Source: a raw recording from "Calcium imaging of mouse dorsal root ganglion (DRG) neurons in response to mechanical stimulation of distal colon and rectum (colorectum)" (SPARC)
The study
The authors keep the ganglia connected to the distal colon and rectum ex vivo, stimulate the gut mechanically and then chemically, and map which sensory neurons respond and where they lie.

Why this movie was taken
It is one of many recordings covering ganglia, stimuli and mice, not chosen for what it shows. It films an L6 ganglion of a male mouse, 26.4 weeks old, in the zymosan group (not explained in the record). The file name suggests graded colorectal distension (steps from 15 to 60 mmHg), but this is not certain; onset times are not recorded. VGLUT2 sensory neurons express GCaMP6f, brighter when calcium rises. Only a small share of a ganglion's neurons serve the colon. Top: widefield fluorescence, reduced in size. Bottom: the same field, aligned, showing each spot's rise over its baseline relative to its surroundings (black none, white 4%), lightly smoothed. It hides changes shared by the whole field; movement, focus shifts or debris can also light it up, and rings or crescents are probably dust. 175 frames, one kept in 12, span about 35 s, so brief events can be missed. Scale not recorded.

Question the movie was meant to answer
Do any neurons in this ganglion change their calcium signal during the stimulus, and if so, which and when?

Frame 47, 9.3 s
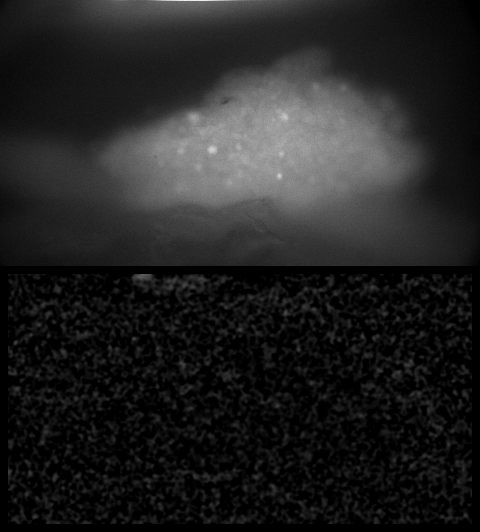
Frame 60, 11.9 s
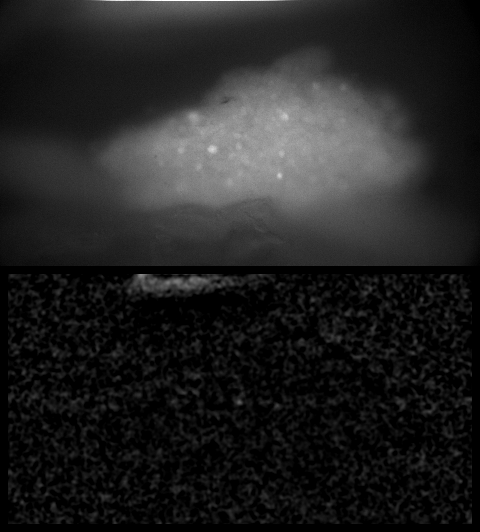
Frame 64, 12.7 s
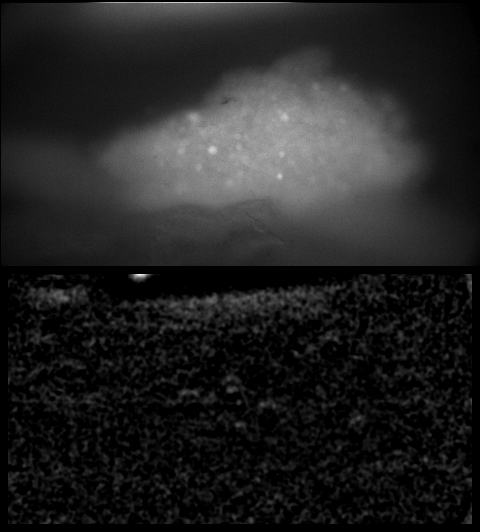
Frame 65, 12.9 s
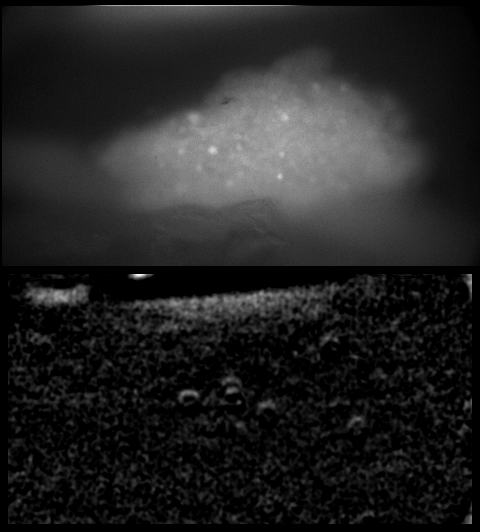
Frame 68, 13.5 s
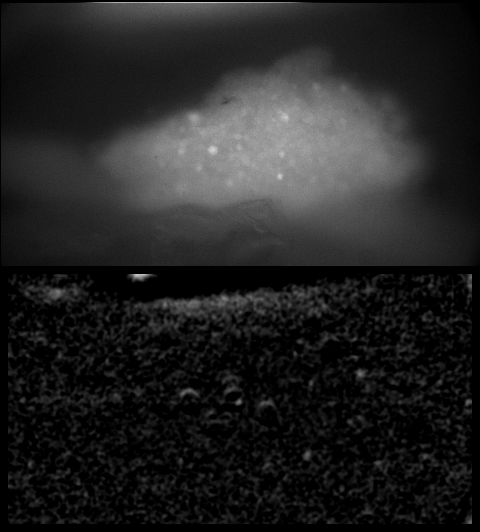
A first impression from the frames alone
One neuron fires in four evenly spaced, growing periods. Calcium in this soma rises in four periods starting near 6.9, 13.1, 19.3 and 25.7 s, each larger than the last, and no fifth period follows near 32 s. Four regular, growing responses that then stop fit a finite series of rising gut pressures better than an intrinsic rhythm. Spontaneous bursting or progressive sensitisation by repetition remain possible because pressure and order are confounded.

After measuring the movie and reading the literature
A gut neuron follows four rising pressure steps
One sensory neuron in a mouse spinal ganglion brightened four times, more strongly as the series went on, and three of the four times just after the tissue was jolted, as expected of a colon-stretch neuron during a standard series of four rising pressures.

Two limits come first. No pressure trace exists, so pressure and order cannot be separated. And one of two shear movies is not a clean negative: in other3 the neuron is also active in all four time windows (2.7, 1.4, 2.2, 1.6%), without growth.

The observation is real. A small soma in the upper right of this L6 ganglion brightens in four plateaus from 7.2, 13.3, 19.7 and 26.0 s, with mean rises of 1.6, 2.6, 4.65 and 5.95%, then falls silent. None of 1470 sham positions does the same.

Processing is unlikely to have made it. The growth is in the raw panel with either background ring, with none, and in odd and even frames separately. Keeping one frame in 12 blurs onsets by about 0.2 s but cannot create seconds-long plateaus. Stabilisation and movement do leave errors: resting-bright cells drift up to 1.4% here and fall as much as 4.5% in the repeats, so exact sizes of the last two steps are uncertain. Widefield light could also mix overlapping cells.

The reader's interpretation, a finite series of gut pressures rather than an intrinsic rhythm, is supported. Distending the colon tugs the ganglion, and the stabilised frames record the tug as blank border rows. In the three distension movies, 9 of 9 later onsets follow a jolt by 0.2-0.6 s; where jolts come later, so do those responses. In shear movie other7 the tissue moves repeatedly while the neuron stays flat. The first period has no border jolt in any of the three movies, so its timing rests on the neuron and its repeats.

Growth is the weaker half. All three distension movies show four rises, but only the main one clearly grows at every step: in one repeat step 2 is no larger than step 1, in the other step 4 equals step 3. Rising pressure is the likely cause, but this is inferred. Nor is the neuron alone: neighbour B follows steps 2-4 here.

The source explains the rest. Its Methods describe 5-s steps of 15, 30, 45 and 60 mmHg and define classes that respond to all four. The nearest paper opened, PMC6513768, uses the same steps and, by caption, shows such signals; 34% of its L6 colorectal neurons are low-threshold muscular and 18.4% muscular-mucosal. Which class this cell belongs to is untested.

Conclusion: one ordinary example of a reported response class. Nothing beyond the example is new.

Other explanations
1. Intrinsic bursting, about 2%. For: near-regular spacing; activity in similar windows in shear movie other3 (correlation 0.45-0.52). Against: 9 of 9 onsets 0.2-0.6 s after a jolt; silent in other7.
2. Sensitisation or order effect as a contributor to the growth, about 20%. For: pressure and order are always confounded. Against: step 2 is no larger than step 1 in other5, and step 4 equals step 3 in other6. Recording order between movies is unknown, so carry-over is untested.
3. Motion, focus or dust, about 2%. For: control cells drift up to +1.4% in the main movie and down by as much as 4.5% in the repeats at step 4. Against: 0 of 1470 shams; compact shape, not a crescent; other7 moves without a rise in A; A rises when bright controls in the repeats fall. Motion may still bias the exact step 3-4 sizes.
4. Response to gut contraction evoked by distension, or to a valve event shared with shear rather than to stretch, about 3%. For: other3. Not separable without pressure or gut video.

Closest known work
PMC6513768 (opened in part) is nearest: same group, ex vivo mouse L6 ganglion, GCaMP6f, 15-60 mmHg 5-s steps; caption of Fig. 3B describes signals to graded distension; 34% of L6 colorectal cells are low-threshold muscular, 18.4% muscular-mucosal. Differs: no zymosan in passages read; it classifies by spike transients rather than amplitude, because amplitude varies between cells.
PMC7991386 (opened in part): same steps and classes, 456 neurons; this animal and cell not identified.
PMC4220011 and PMC12401814 (search results only; not opened).
Left as new: nothing beyond one more example cell.

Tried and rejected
My first draft said the stepped pattern was absent in 2 of 2 shear movies, that control cells stayed within about 1.2%, and that other5's responses came 0.6 s late; checks corrected all three. Registering the deposited movie gave only small residuals because it is already stabilised; border rows were used instead. Half-maximum onset times picked up neighbouring periods and were replaced. The dust pattern is built from step-4 frames, so its height is circular and only its jump times are used. Dust principal components mixed with a neuron. The ganglion mask excluded B, which was measured directly. A check failed on a missing module.

